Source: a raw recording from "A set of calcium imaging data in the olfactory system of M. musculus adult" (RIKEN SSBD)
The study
The authors use in vivo two-photon GCaMP imaging at several stages of the adult mouse olfactory system, comparing activity during nasal airflow with activity during odors at several dilutions.

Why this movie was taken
It is one trial of a series that includes odor trials and increased-airflow trials. The odor, amyl acetate 1:2000, is inferred from the file label. The tissue is olfactory bulb glomeruli; that the signal comes from mitral/tufted cell dendrites is inferred. GCaMP (variant not recorded) brightens when calcium rises. Artificial sniffing is inferred at one cycle per 0.6 s. Stimulus times are not recorded; onset is put at about 43 s from signal timing in sampled trials of the series. Both panels show the same 497 x 24 µm strip (0.66 µm per pixel, enlarged 3x). Top: gray fluorescence, lightly smoothed. Bottom: dF/F against the mean of 36-41 s, blurred by 4 µm: black no change, red to yellow to white increases, blue to cyan decreases. The 265 frames, each the mean of 3 scans, are 0.106 s apart and cover 36.0-63.9 s of a 70 s recording. There is no motion or bleaching correction, so shifts or fading can mimic signal changes.

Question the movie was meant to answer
Does fluorescence along the strip change around the odor period, and if so where, when and in which direction?

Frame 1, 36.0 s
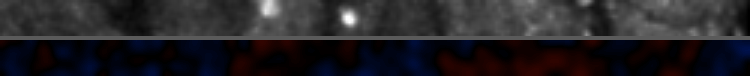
This strip probably crosses several glomeruli of the olfactory bulb, where axons of sensory neurons carrying the same odorant receptor converge onto the apical dendrites of mitral and tufted cells. Moderately bright neuropil is divided by dimmer gaps into stretches roughly 50-100 µm wide, a plausible glomerular size, though the borders are uncertain. Two compact bright bodies about 10 µm across may be juxtaglomerular or tufted cell somata; high resting GCaMP fluorescence need not mean that they are firing.

In other work, sensory axons release glutamate onto these dendrites, depolarization admits calcium, and periglomerular and short-axon cells provide inhibition. Sensory neurons can also respond to airflow itself, so artificial sniffing may rhythmically drive the glomeruli before any odor arrives. The experiment asks how amyl acetate changes that ongoing activity: receptor-driven excitation should raise calcium in some glomeruli, while inhibition or loss of airflow drive could lower it in others.

At present the dendrites are near their resting calcium level, about 7 s before the inferred odor onset. The departures from baseline are weak and of both signs, with a slight broad elevation in one glomerulus-sized stretch and its surroundings. That could be one phase of the sniff cycle, spontaneous activity, noise or slight tissue movement; a single frame cannot tell.

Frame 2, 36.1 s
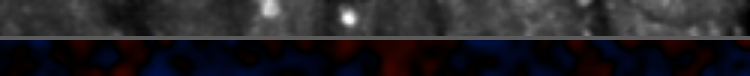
The glomeruli remain near resting calcium, with no identifiable response in this 0.1 s. The broad, slight elevation noted at 36.0 s has already gone. That stretch now sits at or just below baseline, while a different weak rise about 20-30 µm wide appears in the neuropil beside the more compact bright cell body. Both putative somata keep their place and brightness.

The quick fade does not settle what the first elevation was. Calcium must be pumped out of the dendrites and released by GCaMP before fluorescence falls, so a large transient spanning a glomerulus should have left some residue. This fall, however, is only about 6% of resting fluorescence. A shallow ripple on calcium that ongoing sensory input already keeps raised could drop by that much in 0.1 s as a sniff's input wanes. Scan noise or slight tissue movement could also do it: 0.1 s is only about a sixth of the inferred cycle. A real airflow rhythm should recur in the same glomeruli roughly every six frames.

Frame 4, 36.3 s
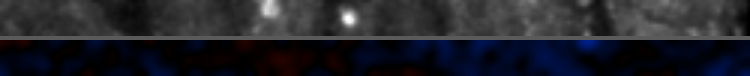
The glomeruli are still near resting calcium, but one stretch now sits slightly below baseline in a more organized way than before. The neuropil between the two dim gaps beyond the compact cell body, roughly 100 µm wide and the same stretch that was slightly raised at 36.0 s, dips and stays low for two successive frames, about 0.2 s. Much of the strip dipped at first; the region around the two putative somata then returned to baseline or slightly above. The weak rise beside the compact body is gone after a single frame, so it was probably noise or slight movement.

Persistence and a match to tissue borders make pure scan noise less likely here. The dip could be the trough between sniffs, as calcium is cleared from mitral/tufted dendrites while sensory input pauses, or a brief local inhibition. A small focus shift could also do it, since the strongest decrease lies beside the dim gap, where slight movement matters most. Recovery and recurrence after about 0.6 s would favor airflow drive.

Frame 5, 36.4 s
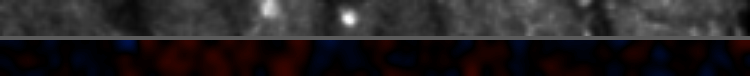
The glomerular dip has ended: the neuropil beyond the compact cell body is back around its resting level, with only small patches of either sign. It therefore lasted about 0.2 s. Calcium re-entering mitral/tufted dendrites on a new sniff could raise GCaMP fluorescence this quickly, but so could tissue returning to focus.

Another stretch, roughly 70 µm wide between a dim gap and the larger putative soma, is now slightly above baseline, and the rise extends around that soma. The neuropil at the soma was already weakly raised in the previous frame, so this may be a small input-driven calcium rise in one glomerulus and its border. The area around the compact body sits slightly below baseline, so the strip is not brightening uniformly. Still, the change is no larger than earlier fluctuations and should not yet count as a response. A true GCaMP transient should outlast this frame; a sniff-locked one should return in this same stretch around 37.0 s.

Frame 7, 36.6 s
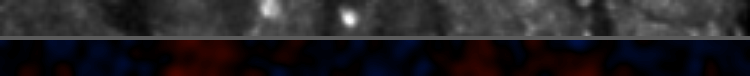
The glomeruli are still near resting calcium, but two neighbouring stretches of neuropil are holding weak rises. The one between the dim gap and the larger putative soma has stayed slightly above baseline since 36.4 s, now narrowed to a core about 50 µm wide. It passes the first test set earlier, outlasting a single frame, so a small calcium rise in the dendrites of one glomerulus is more plausible, though slow focus drift would also persist.

The stretch that dipped around 36.3 s is now weakly raised for a second frame, about half an inferred sniff cycle later. Airflow-driven input could produce that swing, but one swing does not make a rhythm.

Between them, the neuropil just beyond the compact body dropped for one frame and has mostly recovered. With its onset and recovery each taking about 0.1 s, slight movement or noise is likelier than inhibition. Both putative somata are unchanged.

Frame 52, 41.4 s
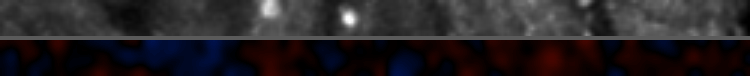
One glomerulus has kept a steady sniff-rate rhythm from 36.6 to 41.4 s, with no sustained shift from resting calcium and about 1.6 s to go before the inferred odor onset. The stretch beyond the compact cell body, between the two dim gaps, rises and falls about once every 0.6 s, about 7% either side of its mean and most strongly at 38.3 s (about +13%). The latest cycle is typical: slightly above baseline at 40.8 s, below at 41.0-41.1 s and above again by 41.3-41.4 s. This swing stands well clear of that in the other stretches, which supports airflow rhythmically driving the sensory axons onto these dendrites. In earlier work, airflow alone excited sensory axons in about half of glomeruli (PMC13116878). The compact soma does not shift sideways in time with it, though rhythmic focus change could still contribute.

The stretch beside the larger putative soma follows only loosely. It rose about 9% at 37.2-37.3 s, was raised again at 40.9-41.0 s, and is now low, so sniffs may drive it weakly on top of a slower wander. Both putative somata show no clear change.

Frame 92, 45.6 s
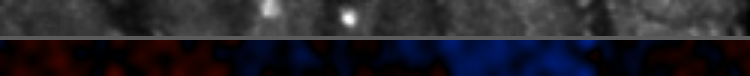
Amyl acetate has probably reached the nose: from about 43.4 s, two stretches are excited while a third, the sniff-driven glomerulus, is suppressed. At the end of the strip beyond the larger soma, a stretch at least 70 µm wide, cut by the field edge, rises about 18% by 43.6 s and fades within about half a second, leaving a residue of about 5% still faintly present. The stretch beside the larger soma follows from about 43.8 s, climbing from about 13% below baseline to 21% above at 44.5 s, then falling back near baseline. Sensory axons probably excite both; the first response may be cut short by receptor adaptation or feedback inhibition.

The glomerulus between the two dim gaps falls to about -14% by 43.5 s, misses its next sniff peak, and stays low to 45.6 s, with a weak rhythm on the lowered mean. Periglomerular or short-axon cells could be releasing GABA onto these dendrites or the sensory axons; stronger glomerular excitation accompanies stronger suppression of others in other work (PMC11908152). The fall begins within 0.1 s of the first rise, so direct inhibition of the receptor neurons by the odor is equally possible. Bleaching cannot explain changes of opposite sign. Both putative somata hold nearly steady.

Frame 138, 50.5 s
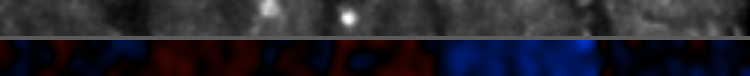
The same glomerulus is still suppressed about 7 s after the responses began. Its neuropil, between the two dim gaps, stays about 15% below baseline on average and below it through every sniff cycle. Nothing yet suggests recovery or adaptation, so the inhibition, or the loss of sensory input, is probably being maintained.

Calcium here still swings on that lowered mean: lowest at 50.1-50.2 s, higher at 49.8 and 50.4 s. This trough and the earlier ones near 36.3, 41.0-41.1 and 45.3 s fall close to whole multiples of 0.6 s apart, which strengthens the case for a sniff-locked rhythm. Airflow drive is therefore probably reduced rather than abolished, though rhythmic tissue movement could contribute.

The stretch beside the larger putative soma is meanwhile excited in brief bursts, reaching about 19% at 46.9 s and about 10% near 46.3, 48.1 and 48.7 s, then smaller by 50 s. Several are spaced by one or two sniffs, so odor or airflow input probably drives these dendrites on some inhalations. The residual rise at the end of the strip, beyond that soma, fades to baseline by about 50 s, as an adapting or cleared response would. Both somata hold steady, arguing against general bleaching.

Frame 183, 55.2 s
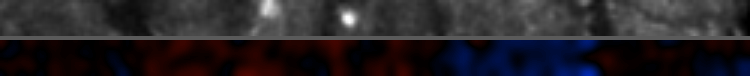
The suppressed glomerulus has still not recovered, about 12 s after the inferred odor onset. Its neuropil, between the two dim gaps, stays below baseline through a whole sniff cycle. Inhibition, or loss of sensory input, is therefore probably still being maintained, but without the odor's end time I cannot tell ongoing stimulation from a lasting aftereffect.

Calcium in these dendrites still rises and falls: the deficit is shallow at 54.6-54.7 s, deepest at 54.8-54.9 s and shallow again by 55.1-55.2 s. That trough roughly fits the earlier 0.6 s series, supporting residual airflow drive. The brief, patchy easing now is probably the high phase of the cycle, not the start of recovery. The persistently low spot beside the far gap may be exaggerated by slight movement.

The stretch beside the larger putative soma went from slightly low at 54.6 s to weakly raised at 55.0-55.2 s, so its elevation is neither steady nor clearly sniff-locked. Both somata hold steady.

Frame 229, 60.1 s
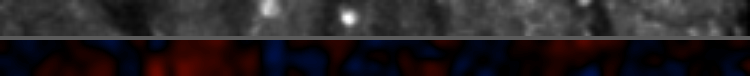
The suppressed glomerulus recovers between about 55.4 and 56.4 s, over roughly two sniffs. Its dendrites make one last deep trough at 55.4 s, rise partway at 55.8 s, dip less at 56.1 s and are above the pre-odor level by 56.4 s. From then to 60.1 s calcium swings through baseline again: slightly above it at 59.4-59.5 s, below at 59.6-59.8 s and around or above it by 59.9-60.1 s. The mean remains 1-2% low, but quiet parts of the strip have sunk by about as much, so slight bleaching is enough to explain that.

Inhibition has probably lifted, or sensory input returned, as odor cleared from the nose; with no recorded odor end, adaptation during continued odor is also possible. A recovery this quick, about 12 s after the fall, suits the end of a stimulus. It argues further against bleaching as the cause of the suppression, though a reversible focus shift remains possible. The trough near 59.7 s fits the earlier 0.6 s series, so airflow drive persisted beneath the suppression, unless tissue movement follows the same rhythm.

The stretch beside the larger putative soma dips to about 5% below baseline around 56.3-58 s, then rises about 11% at 60.0-60.1 s across most of its width. This is probably a small burst of input, too late to assign to the odor.

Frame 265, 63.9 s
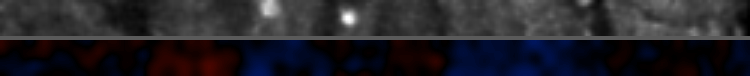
The formerly suppressed glomerulus is again swinging through its pre-odor calcium level. Its neuropil, between the two dim gaps, has kept a swing of nearly 7% either side of its mean since 60.1 s. In the last cycle it is low at 63.3-63.4 s, near baseline at 63.5 s, clearly raised at 63.6 s, fading at 63.7 s and low again by 63.8-63.9 s. These troughs, about 0.6 s apart, extend the earlier series. Sensory axons are therefore probably driving the mitral/tufted dendrites with each airflow cycle, and the present decrease is the low phase rather than renewed inhibition.

The suppression seen at 45.6-55.2 s thus looks reversible, which favors lifted inhibition or restored input, though rhythmic tissue movement could add to the swing.

The stretch beside the larger putative soma fires the largest event of this period: its calcium builds from about 61.4 s to 19% above baseline at 61.8 s, then falls. That is nearly as large as its rise at 44.5 s, yet comes about 5 s after the suppression ended. These dendrites therefore also burst without the odor, perhaps through external tufted cells or waning inhibition, so their rises alone are weak evidence of an odor response. They are low at 63.5-63.6 s and weakly raised at 63.8-63.9 s. Both somata stay steady.

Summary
In an olfactory glomerulus, sensory axons excite mitral/tufted dendrites while local interneurons restrain both. Calcium in these dendrites, the inferred GCaMP source, therefore reflects the balance of input and inhibition.

From 36.0 to about 43.4 s the strip stayed near rest. One stretch about 100 µm wide, probably a glomerulus, swung about 7% either side of its mean every 0.6 s, as airflow-driven sensory input would predict. At 43.4-43.5 s it dropped, missed a sniff peak, and stayed about 14-15% low until about 55.5 s, with a weaker rhythm on the lowered mean. It recovered by 56.4 s and swung through baseline to the end.

Excitation began with the drop. The stretch at the end of the strip beyond the larger soma rose about 18% at 43.6 s and largely faded within half a second. The stretch beside that soma rose to about 21% at 44.5 s and burst again until about 50 s, but also at 61.8 s. Both putative somata showed no comparable change.

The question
Yes, in both directions. One glomerulus-sized stretch between two dim gaps falls from about 43.4 to 55.5-56.4 s. The end stretch rises briefly at 43.5-44.0 s, and the stretch beside the larger soma rises from 43.8 s in bursts. Opposite signs, recovery and an unchanged compact soma argue against bleaching or whole-field movement; a local focus shift is not fully excluded.

The movie shows where, when and in which direction, but only partly that odor is the cause. Stimulus times are unrecorded, and the estimate of 43 s came from signals in this series. In the companion increased-airflow trial, the suppressed glomerulus instead brightens, by up to about 40%, for about 12 s, so added airflow does not explain its fall. The end stretch barely changes there (at most about 5%), so its transient is probably odor-specific. The stretch beside the larger soma is also excited by airflow and bursts late in this trial, so its odor link is weak. One trial of each cannot identify the mechanism.

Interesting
1. Suppression lasts about 12 s without obvious adaptation, whereas the end stretch's excitation shrinks within half a second and the airflow response of the same glomerulus decays over seconds. Sustained lateral inhibition or continued receptor inhibition could do this. In other work, stronger excitation of some mitral/tufted glomeruli goes with stronger suppression of others (PMC11908152). I am confident of the persistence, not of the mechanism. Imaging sensory axons and mitral/tufted dendrites separately, with and without GABA receptor block, would help distinguish them.

2. The rhythm continues during suppression, but its amplitude falls by about a third, from about 7.5% to about 4.6% of resting fluorescence. The odor therefore lowers the mean and weakens the sniff-locked drive too. Confidence is moderate: the rhythm does not follow sideways movement, but focus was not tracked and GCaMP may respond nonlinearly. Record airflow, correct motion, and vary the sniff rate.

3. Suppression begins within about 0.1 s of the first excitation and reaches much of its depth in 0.2-0.3 s, whereas recovery takes about 1 s, roughly two sniffs. Inhibition might begin within one sniff and end as odor clears. The near-simultaneous start does not prove that the excited stretch inhibits the other; both may follow the same inhalation. Confidence is low to moderate, since GCaMP kinetics and sniff phase affect both edges. Average trials aligned to measured odor concentration, and vary odor duration, dilution and onset phase.

